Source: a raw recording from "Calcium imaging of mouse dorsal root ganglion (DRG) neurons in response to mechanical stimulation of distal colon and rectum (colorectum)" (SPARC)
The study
The authors harvest mouse colorectum with its spinal nerves and T12 to S1 DRGs, keep them in warm Krebs solution, and image DRG neurons while the colorectum is stimulated mechanically (distension, mucosal shear) and then chemically (acidic hypertonic solution, inflammatory soup), to learn which neurons respond and in which ganglia they lie.

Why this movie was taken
It is one of many recordings made to survey these responses. It shows an L5 DRG of mouse 20200924 (saline group; sex and age not given), live and still connected to the colorectum. VGLUT2 sensory neurons express GCaMP6f, brighter when calcium rises; only a small share of a ganglion's neurons serve the colon. The file name indicates graded distension, in steps from 15 to 60 mmHg; onset times are not recorded. Left: widefield fluorescence, reduced in size. Right: the same field, aligned, showing each spot's rise over baseline relative to its surroundings (black none, white 6%), lightly smoothed in space and time. It hides field-wide changes, and movement, focus shifts, debris or dust can light it up. 175 frames, one in 7 of 1225, so brief events can be missed; complete recordings in this series last about 30 to 35 s. Frame times and scale are unknown.

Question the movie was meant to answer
Do any neurons in this ganglion change their calcium signal during colorectal distension, and if so, which ones and when?

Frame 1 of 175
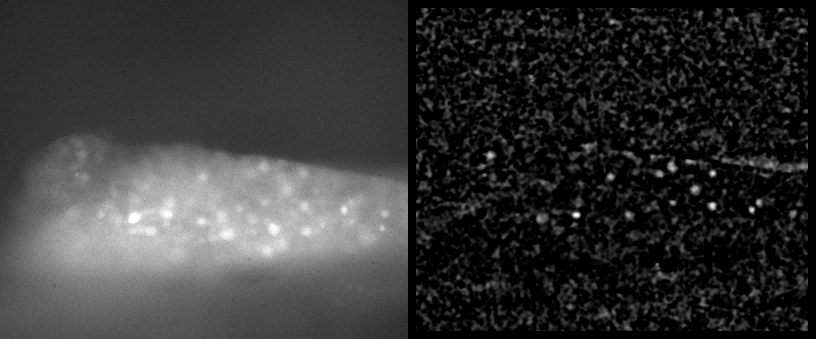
This L5 ganglion houses the cell bodies of sensory neurons whose axons run out to the periphery and inward to the spinal cord. In colonic afferents, stretch of the gut wall opens mechanosensitive channels in the endings. The resulting spikes travel along the axon and can invade the soma, where voltage-gated calcium channels open and GCaMP6f brightens. Each spike burst should therefore appear as a quick rise and slower decay in one soma. Distension will test which cells do this; most L5 neurons serve the hindlimb and other somatic targets, so few responders, or none, would be unsurprising.

The ganglion is intact, with dozens of VGLUT2 somata standing out from a diffuse glow of out-of-focus cells and fibres. Their resting brightness differs, which reflects reporter level, depth and resting calcium together, so a bright soma is not necessarily an active one. About a dozen soma-sized spots already sit above baseline in the difference map, scattered through the ganglion. Some of these neurons may be ending earlier or spontaneous activity, but early bleaching or a slight focus offset could produce the same pattern, and the ganglion's upper edge is also lit, which favours some movement. Nothing yet ties these signals to distension; whether they fade together or individually will help decide.

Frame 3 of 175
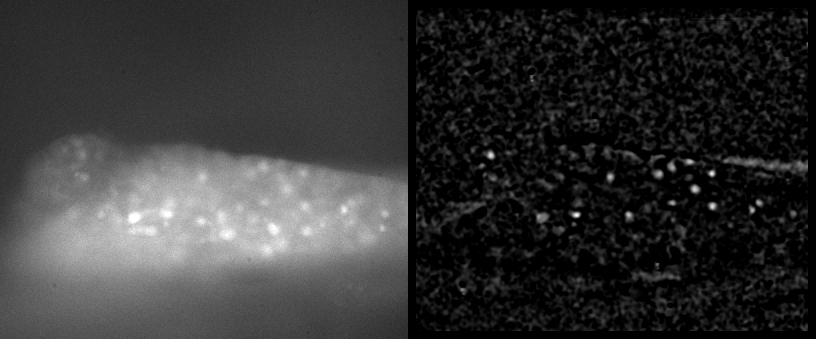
No neuron has visibly started or stopped responding. The same dozen or so somata stay above baseline at nearly the same strength, and no new cell joins them. If this recording lasts the usual 30 to 35 s, only about 0.4 s has passed. Somatic calcium clears slowly because pumps and buffers must remove it after spiking ends, and the map is also smoothed in time, so a plateau this short fits calcium left from earlier firing, continuing activity, or a fixed offset from bleaching or focus.

The background speckle weakens while these spots hold, so they are real features of individual cell bodies rather than random noise, though that does not make them calcium signals. The ganglion's upper edge, which has no reason to carry a somatic transient, also stays lit, so a small displacement or focus difference from baseline remains a live explanation. The system looks to be at its starting state, with no identifiable distension response yet.

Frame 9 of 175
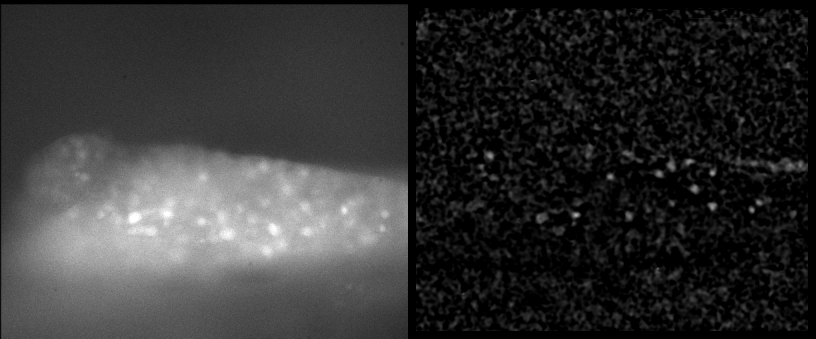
The ganglion begins to move, and the neurons that started above baseline fade with it rather than one by one. The dozen or so somata stay nearly constant for most of this roughly 1.2 s, if the recording lasts the usual 30 to 35 s. Then, in the last 0.4 s or so, as the ganglion shifts by about a third of a soma's width, nearly all lose a quarter to a third of their signal, in the small lobe as well as the main body. No new cell lights up. Independently firing neurons should decay on their own schedules, each set by when its spikes stopped and how fast its pumps clear calcium.

The ganglion's upper edge weakens over the same step, so displacement or refocusing is a likelier cause than the end of a common burst, and bleaching would not start so late. The shift may be the first distension step pulling through the attached nerve: a second L5 recording from this mouse, given the same kind of stimulus, shifts within a frame or so of this one. No pressure trace confirms it, and no neuron yet qualifies as a responder.

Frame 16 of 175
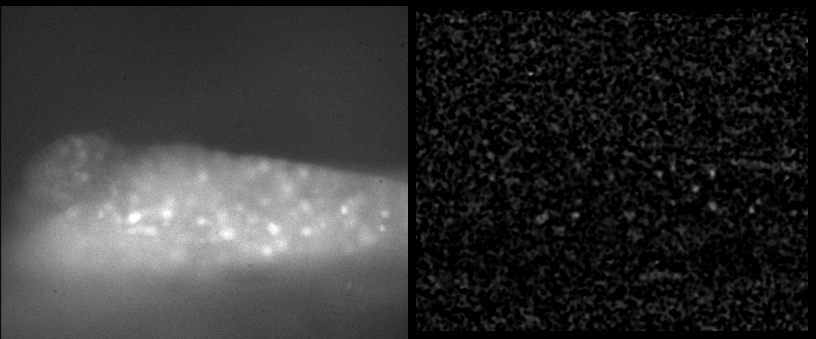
The ganglion settles into its new position within a frame or two and holds it, with no neuron starting a calcium rise. Over roughly another 1.3 s, if the recording has the usual length, the somata that began elevated keep dimming, more slowly than during the shift itself. About half a dozen in the main body and one in the small lobe persist as weak remnants. No soma outside the original group brightens strongly and none of the fading ones recovers fully, so nothing resembles a fresh spike burst.

The fade is uneven between cells, but unequal starting strength, depth or bleaching could spread it out as easily as different rates of calcium clearance. The upper edge weakens too, so a shared optical or mechanical cause still explains most of it. If this is a low-pressure step, silence is unsurprising: all seven L5 colorectal afferents found in an earlier survey with this kind of preparation were high-threshold [PMC6513768]. Colonic afferents here may equally be out of plane, or not spiking enough to load their somata visibly.

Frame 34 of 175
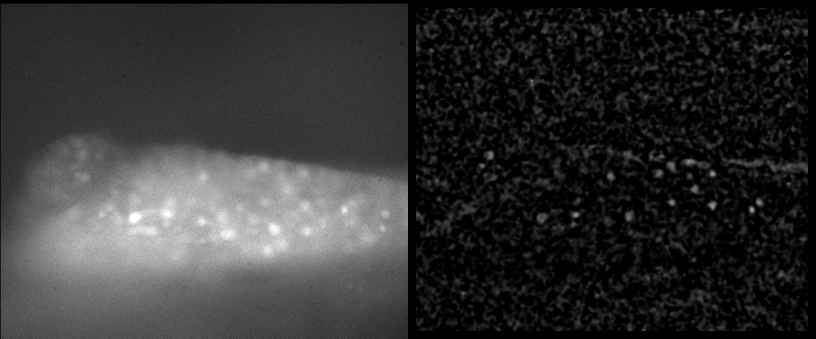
The ganglion slips more than half of the way back toward its opening position, and about a dozen neurons read high again with it, which looks like movement rather than colonic afferents firing. For most of these roughly 3 s, if the recording has the usual length, it stays displaced while the somata keep weak, fairly steady signals. Then, within the last half second or so, cells in the main body and the small lobe strengthen together, mostly by a third or more, at sites that were already elevated at the start.

The ganglion's upper edge sharpens in the map at the same moment. A neuron's calcium entry cannot light a tissue border, so the change in position or focus probably drives most of the rise, and the rebound weakens bleaching as the main cause of the first fade. The displaced spell has lasted a little under 5 s; in an earlier study with this kind of preparation each pressure step lasted 5 s [PMC6513768], so this may be the first step being released. Small calcium rises may be hidden beneath the shift, and no responder can be named yet.

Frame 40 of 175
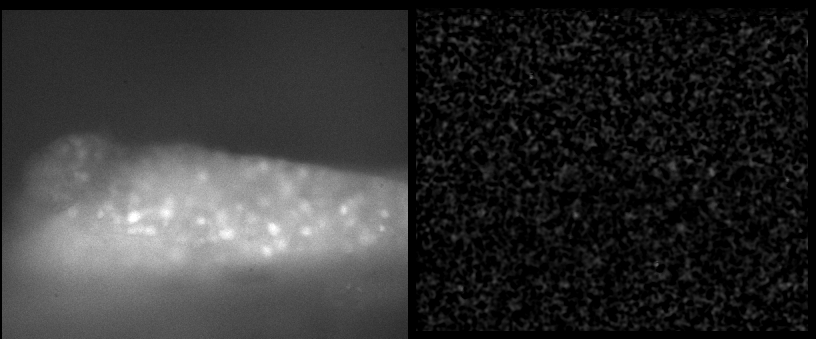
The ganglion is displaced a second time, farther than the first, and no neuron shows a calcium transient of its own. The dozen or so somata stay raised for most of this roughly 1.1 s, if the recording has the usual length. Nearly all then drop toward the noise within the last 0.4 s or so, in the small lobe and the main body alike, as the ganglion shifts by a little over half a soma's width in a single frame.

Much of the upper edge's signal goes with them, while a soma at the junction of the small lobe and main body begins to lift. Calcium left by a burst would drain over many frames and at a rate that differs between cells, so such an abrupt shared loss fits moving or refocusing tissue much better than pumps working in step. A second L5 recording from this mouse, and one from another mouse, shift at this same frame, which strengthens the idea that a pressure step pulls the ganglion through its nerve. Motion could also mask small responses, so this quieter map does not prove that colonic afferents are silent.

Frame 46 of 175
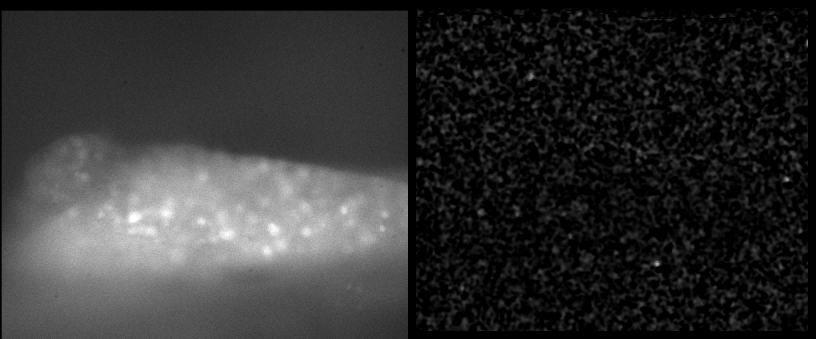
The ganglion holds its second displaced position, and no neuron shows a time course that looks like spiking over this roughly 1.1 s, if the recording has the usual length. The group that collapsed together does not recover. The soma at the junction of the small lobe and main body finishes lifting within a few frames and then stays about 1.5% above baseline, and one bright soma near the lower margin is faintly raised as well. Sustained firing could do this, but both began as the ganglion shifted, and a new focus would favour some cells while dimming others.

A few pinpoint signals also strengthen and hold, but they are smaller than the somata. One lies in the bath beyond the ganglion, another at its lower margin and a third just inside the upper border near the end opposite the small lobe. All three match fixed dark specks, so they probably come from dust exposed by realignment.

These signals persist while the aligned image stays shifted. Because the map shows only rises, a slight loss of focus could also hide weak responses. Colonic afferents may be below threshold or absent from this plane; the frames cannot distinguish these.

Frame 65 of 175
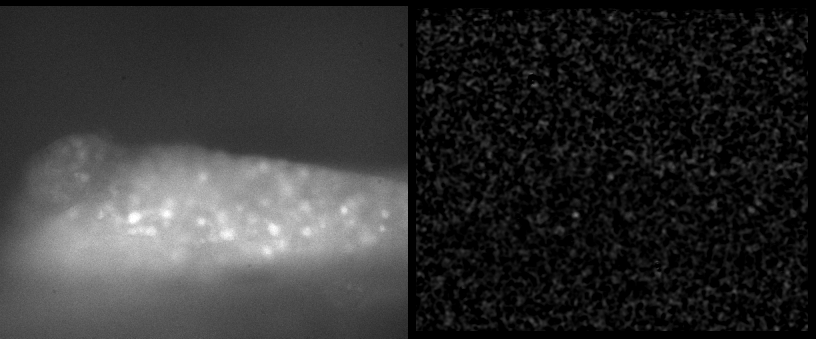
The ganglion holds its displaced position for most of this interval, roughly 3.5 s if the recording has the usual length, and then moves part of the way back, with no neuron showing a clear calcium transient. Until the last half second or so the main-body and small-lobe group stays within the speckle. The soma at the junction of the lobe and main body, and more weakly the bright one near the lower margin, stay raised without building or decaying, and both drop as the ganglion slips back. A spiking neuron would usually lose its calcium over a second or more after firing stops, so their abrupt loss with the shift points to position or focus.

The three pinpoint signals fade together at the same step. This strengthens the dust explanation, because a neuron's calcium would not clear in step with specks in the bath and at the tissue margin.

As they go, one bright soma in the main body shows faintly above the noise. It belongs to the group that rose and fell with earlier movement, so a return toward its former position is likelier than firing, though one frame cannot exclude the start of a calcium rise. No distension response is identified in this plane.

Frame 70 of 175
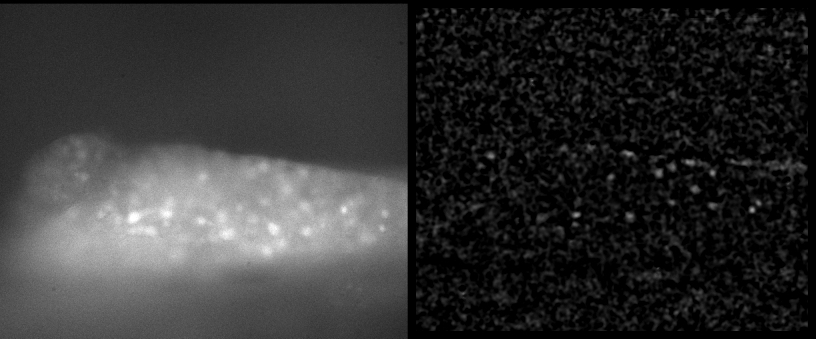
The ganglion appears to have moved back toward the position or focus in which its somata read high, so this is a third shared rise rather than a volley from colonic afferents. Over roughly 0.9 s, if the recording has the usual length, about a dozen neurons lift above baseline. Most of the step comes within the first one or two frames; a few cells strengthen slightly later, and then the group holds.

The upper edge lights up with the somata and strengthens alongside them, which calcium entry into cell bodies cannot explain. The bright soma that appeared first becomes one of this group and does not keep climbing, so its head start no longer suggests a burst of its own. The later strengthening of some cells could reflect depth or continued drift, though small calcium rises could be hidden within it. The second displaced spell lasted as long as the first, as repeated pressure steps pulling through the nerve would predict, but no neuron can yet be tied to distension.

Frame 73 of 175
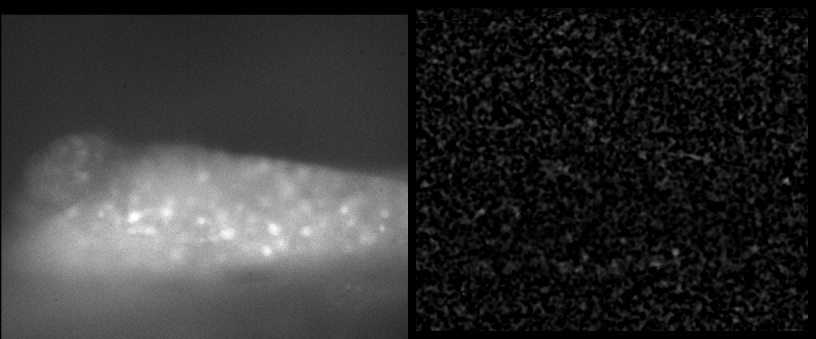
The ganglion is displaced again, this time beyond its previous displaced position, and the neurons' third shared rise ends without any cell keeping a calcium signal of its own. If the recording has the usual length, this takes about 0.5 s. The dozen or so somata hold at first, dim together, and are then lost in the speckle, along with much of the upper edge, as the aligned image makes a shift close to a whole soma's width in one frame. Pumps and buffers in separate neurons would be unlikely to clear calcium so nearly in step.

The pinpoint signals also return. So do the cells that read high during the last displaced spell: the soma at the junction of the small lobe and main body and the bright one near the lower margin both rise as the main group falls. They could be high-threshold neurons starting to load calcium, but they change in the same frame as the shift, and they left with the previous one, so a change of position or focus is likelier. Nothing yet links any of this to distension-evoked firing.

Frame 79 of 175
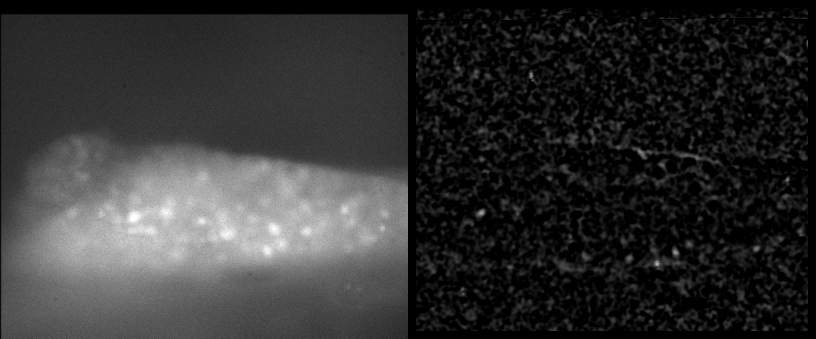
The ganglion holds its farther displacement, and the cells that brighten when it is displaced now stand higher than in the last displaced spell. The soma at the junction of the small lobe and main body and the bright soma near the lower margin strengthen over the first one or two frames, about 0.4 s if the recording has the usual length, and then roughly hold near 2.5% above baseline for the rest of this 1.1 s or so. Several fainter somata along the lower margin rise with them.

A rise confined to some cells and graded with stimulus strength is what high-threshold afferents with continued spiking could produce. However, the upper edge over the main body also strengthens and stays lit, now without the large group of somata that previously accompanied it, and the dust-like pinpoints persist too. The rising cells lie mostly near one side of the ganglion, so tilt or refocusing could favour them together. They remain weak candidates until they rise or decay independently of the edge and the ganglion's position; no link to distension is established.

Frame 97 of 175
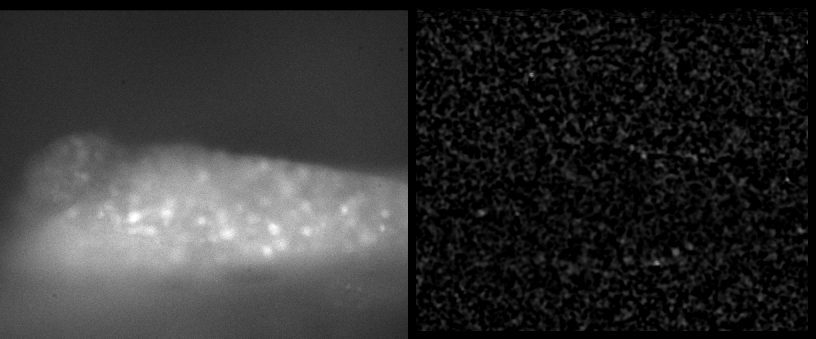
The ganglion holds its displaced position for nearly all of this roughly 3.3 s, if the recording has the usual length, then begins to slip back, and the candidate neurons fail to behave like responders. The soma at the junction of the small lobe and main body and those along the lower margin stay raised without building or decaying. In the final step of about 0.2 s they lose roughly a quarter to two fifths of their signal together. The upper edge fades over the same step, and the aligned image needs less shift. Calcium plateaus ending as firing stops would have no reason to end with the border, so movement or refocusing is the likelier source of their signal.

The bright soma near the lower margin drops somewhat less than the junction soma, but both move in the same direction at the same moment, and the dust-like speck beside it weakens only slightly. That is not an independent decay. The rest of the neurons stay quiet, so no distension response is identified.

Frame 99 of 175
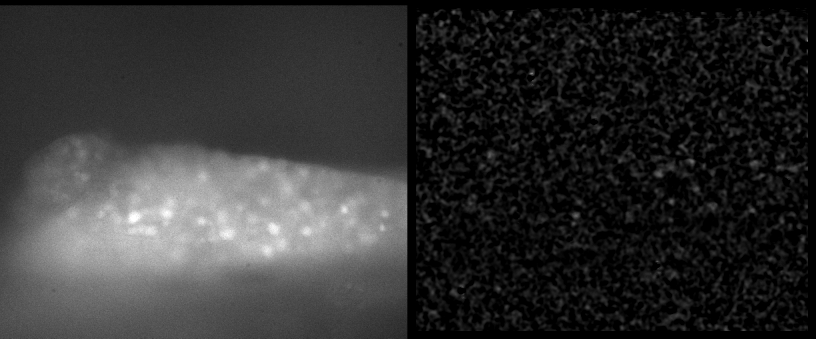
The ganglion moves much further back, and the cells that had stayed raised while it was displaced fall away as the main group returns. The soma at the junction of the small lobe and main body, the bright one near the lower margin and its smaller neighbours sink close to the speckle within a frame or two, about 0.2 to 0.4 s if the recording has the usual length. The dust-like speck beside them fades over the same frames. Calcium clearance after spiking would usually be slower, so these cells' signal probably reflects their sensitivity to tissue position or focus.

Over the same two frames, several somata in the main body and one in the small lobe rise well above the noise, to roughly the level they reached the last time the ganglion slipped back. One set of cells brightening exactly as another dims would need two opposite calcium changes in step, whereas one movement explains both. This looks like the start of a fourth shared rise, and no distension response is identified.

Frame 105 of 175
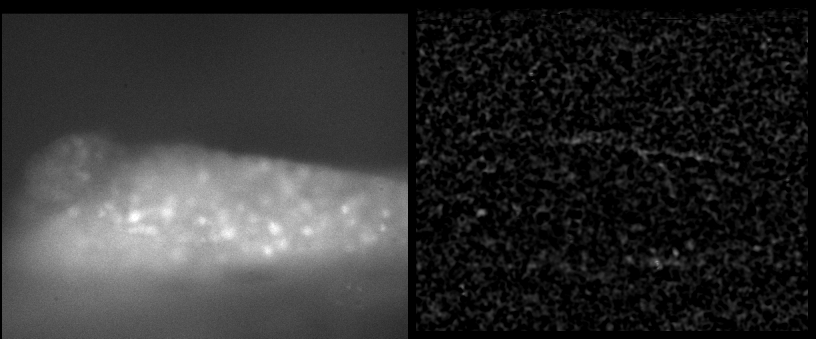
The fourth shared rise continues until another displacement of the ganglion ends it. For about 0.9 s, if the recording has the usual length, roughly ten somata in the main body and one in the small lobe stay slightly above baseline, with part of the upper edge lit beside them. They neither build nor decay much. They then collapse in the same frame in which the aligned image makes a large shift; the slight dimming just before it in the map is expected from its smoothing in time.

The upper edge lights along a different stretch, and the cells that favour the displaced position return at once: the soma at the junction of the small lobe and main body, and the bright one near the lower margin with its neighbours and dust-like speck. Their return with displacement, as the main group drops, supports tissue position or focus, rather than spiking, as the source of both signals. A new pressure step pulling through the nerve probably moves the ganglion, as this displacement comes after the same interval as the earlier ones. No neuron shows an identifiable distension response.

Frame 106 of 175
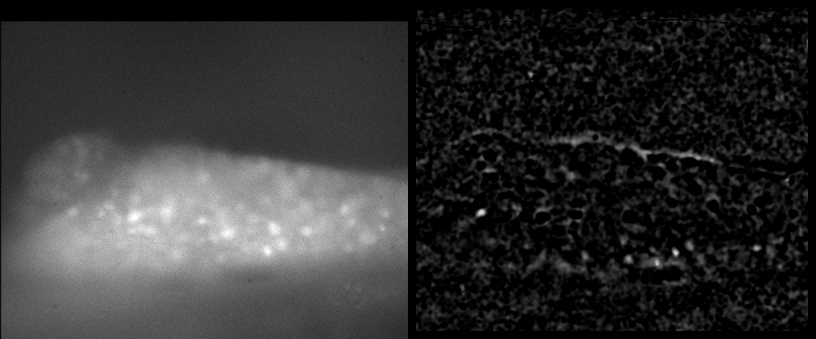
The ganglion is displaced further and probably tilts or changes focus, in a single step of about 0.2 s if the recording has the usual length. Several somata along the lower margin and the one at the junction with the small lobe strengthen together, while the upper edge lights along most of its length, now including the lobe's border. The aligned image also needs a larger shift.

Many main-body somata now read as dark holes, some with faint bright rims. Neurons falling quiet would dim without gaining a rim, whereas a soma slipping out of focus loses light at its centre and spreads it outward. Cells at the lower margin may be coming into better focus at the same moment, so their rise needs no calcium entry.

Distension pulling through the nerve is the probable cause, since a second L5 recording from this mouse makes the same two-frame shift at the same point, though no pressure trace confirms it. A real transient could be hidden in so large a movement; no responder is identified.

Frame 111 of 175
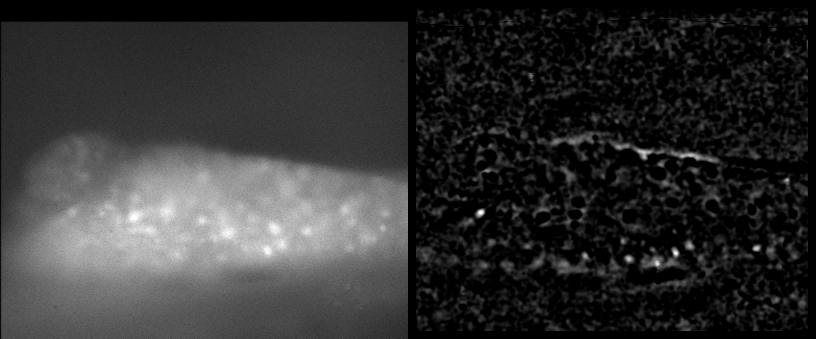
The ganglion holds its further displaced position, while no neuron begins a calcium rise of its own. Over about 0.9 s, if the recording has the usual length, the soma at the junction with the small lobe and the handful along the lower margin climb a little in the first frame or so and then stay level. Continued spiking could sustain such a plateau, but these cells rose with the tissue border and now hold while the displacement holds, so a new position or focus explains them more simply.

The border over the main body strengthens slightly more, while its weaker stretch over the small lobe hardly changes. The aligned image needs no further shift, so the ganglion is resting where it was pulled rather than still moving sideways. Main-body somata remain dark, several with clearer rims, which supports defocus over a fall in calcium. Weak colonic responses in these cells would be hidden, so no responder is identified.

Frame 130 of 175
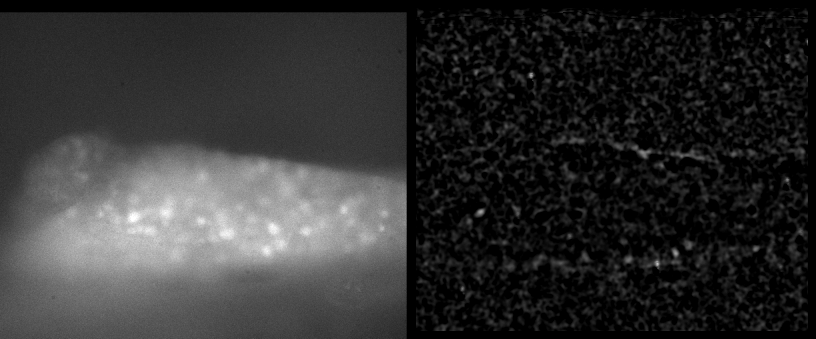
The ganglion stays in its far displaced position for about 3.5 s, if the recording has the usual length, then slips nearly half of the way back in a single step at the end. No neuron shows a calcium transient of its own. During the hold, the soma at the junction with the small lobe and those along the lower margin neither build nor decay. They then lose about two fifths to a half of their signal together with the upper edge, as the aligned image needs less shift, and are still clearly raised when the interval ends.

The dark, rimmed main-body somata mostly fill in over the same step. Many neurons regaining calcium just as others lose it would be an odd coincidence, whereas return toward the earlier focus explains both, supporting defocus.

This pull lasted as long as each of the earlier ones and was the largest, so it is probably the strongest pressure step acting through the nerve, now being released. No pressure trace confirms that. Weak colonic responses in the defocused cells may have been hidden; no responder is identified.

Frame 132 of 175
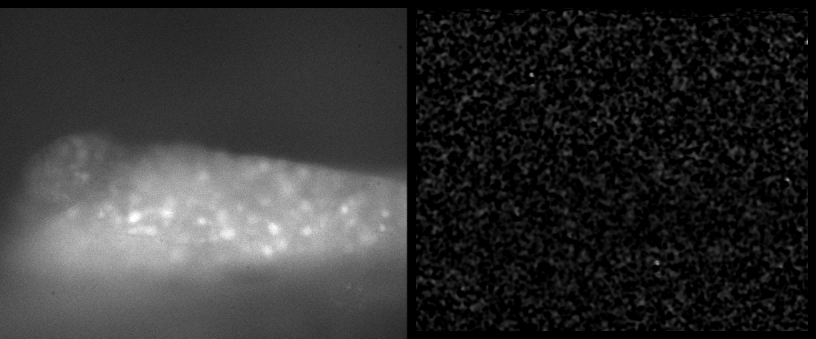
The ganglion slips further back, and the last neurons above baseline lose their signal without showing any calcium time course of their own. Over roughly 0.4 s, if the recording has the usual length, the soma at the junction with the small lobe and those along the lower margin fade through a faint intermediate stage into the speckle. The upper edge goes with them, and the aligned image needs less shift. Calcium clearance could dim a soma this fast only if its load were small, and it would not erase the tissue border, so return toward an earlier position or focus remains the better explanation.

The dust-like pinpoints in the bath, at the lower margin and near the opposite end persist, so the ganglion is probably still partly displaced, much as in its first quiet hold. The main-body somata show no dark centres or rims now, suggesting that their focus is nearly restored. None of them is revealed as raised, so there is no sign of a strong, lasting response hidden by the defocus; a brief or weak one could have been missed.

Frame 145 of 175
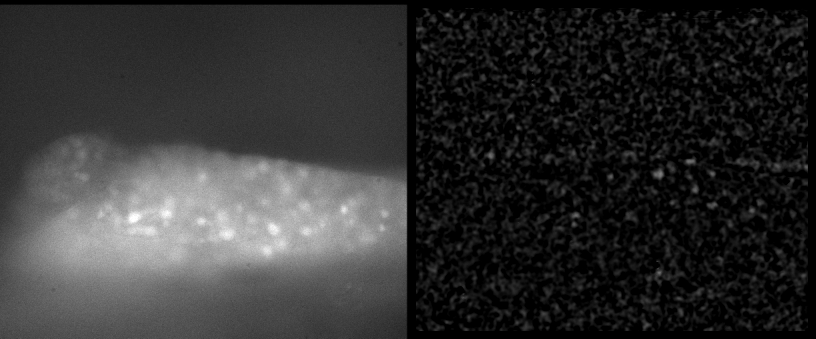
The ganglion is creeping back toward the position or focus in which its main-body neurons read high, and a fifth shared rise is starting. Over roughly 2.4 s, if the recording has the usual length, most somata stay within or barely above the speckle. One just beneath the upper edge of the main body emerges early on, reaches about twice the signal of its neighbours, sags slightly, then strengthens at the end. Several neighbours and a small-lobe soma join it then, as the aligned image makes a further small step back.

That soma leads by a second or more, as a colonic afferent firing slowly could. The upper edge beside it is not lit while it first rises and brightens only faintly just before the group appears, so the border does not explain the head start as it explained earlier rises. Gradual return of the tissue still could, since the dust-like pinpoints fade and the image needs less shift, if this soma is the most sensitive to focus. It is a weak candidate, and would count as a responder only if its signal outlasts or departs from the group's. No link to distension is established.

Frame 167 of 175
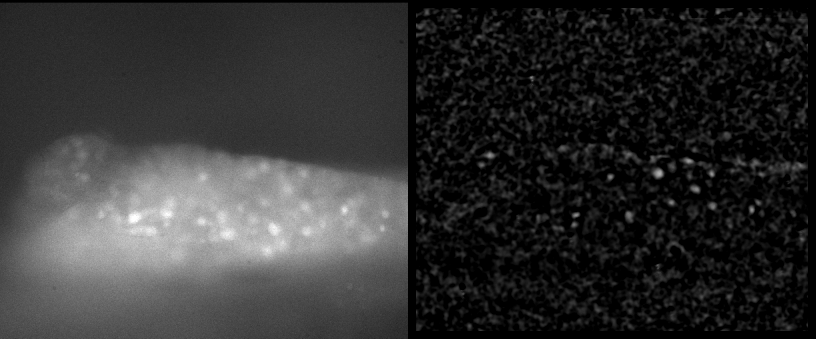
The ganglion settles into the position or focus in which its main-body neurons read high, and they hold their longest shared rise, while one cell departs somewhat from the rest. Over roughly 4 s, if the recording has the usual length, about a dozen somata in the main body and small lobe strengthen, mostly within the first two seconds, then hold with only minor flicker.

The leading soma keeps climbing a little longer and ends at about one and a half times the group's signal. In earlier returns it was mostly level with them or only slightly above, and it now stands about 1% brighter than its neighbours predict. A slow calcium rise in this one neuron could do that, but it shows no decay, and a lasting change of focus or tilt since the large displacement could leave the same offset; other somata also stray from the group by nearly as much. The upper edge strengthens and stays lit alongside them all. A thin curved rim also appears beside the bright former candidate near the lower margin, as expected if that soma shifts or defocuses while others sharpen.

Release of the pull through the nerve probably returned the tissue. The leading soma stays a weak candidate; no distension response is identified.

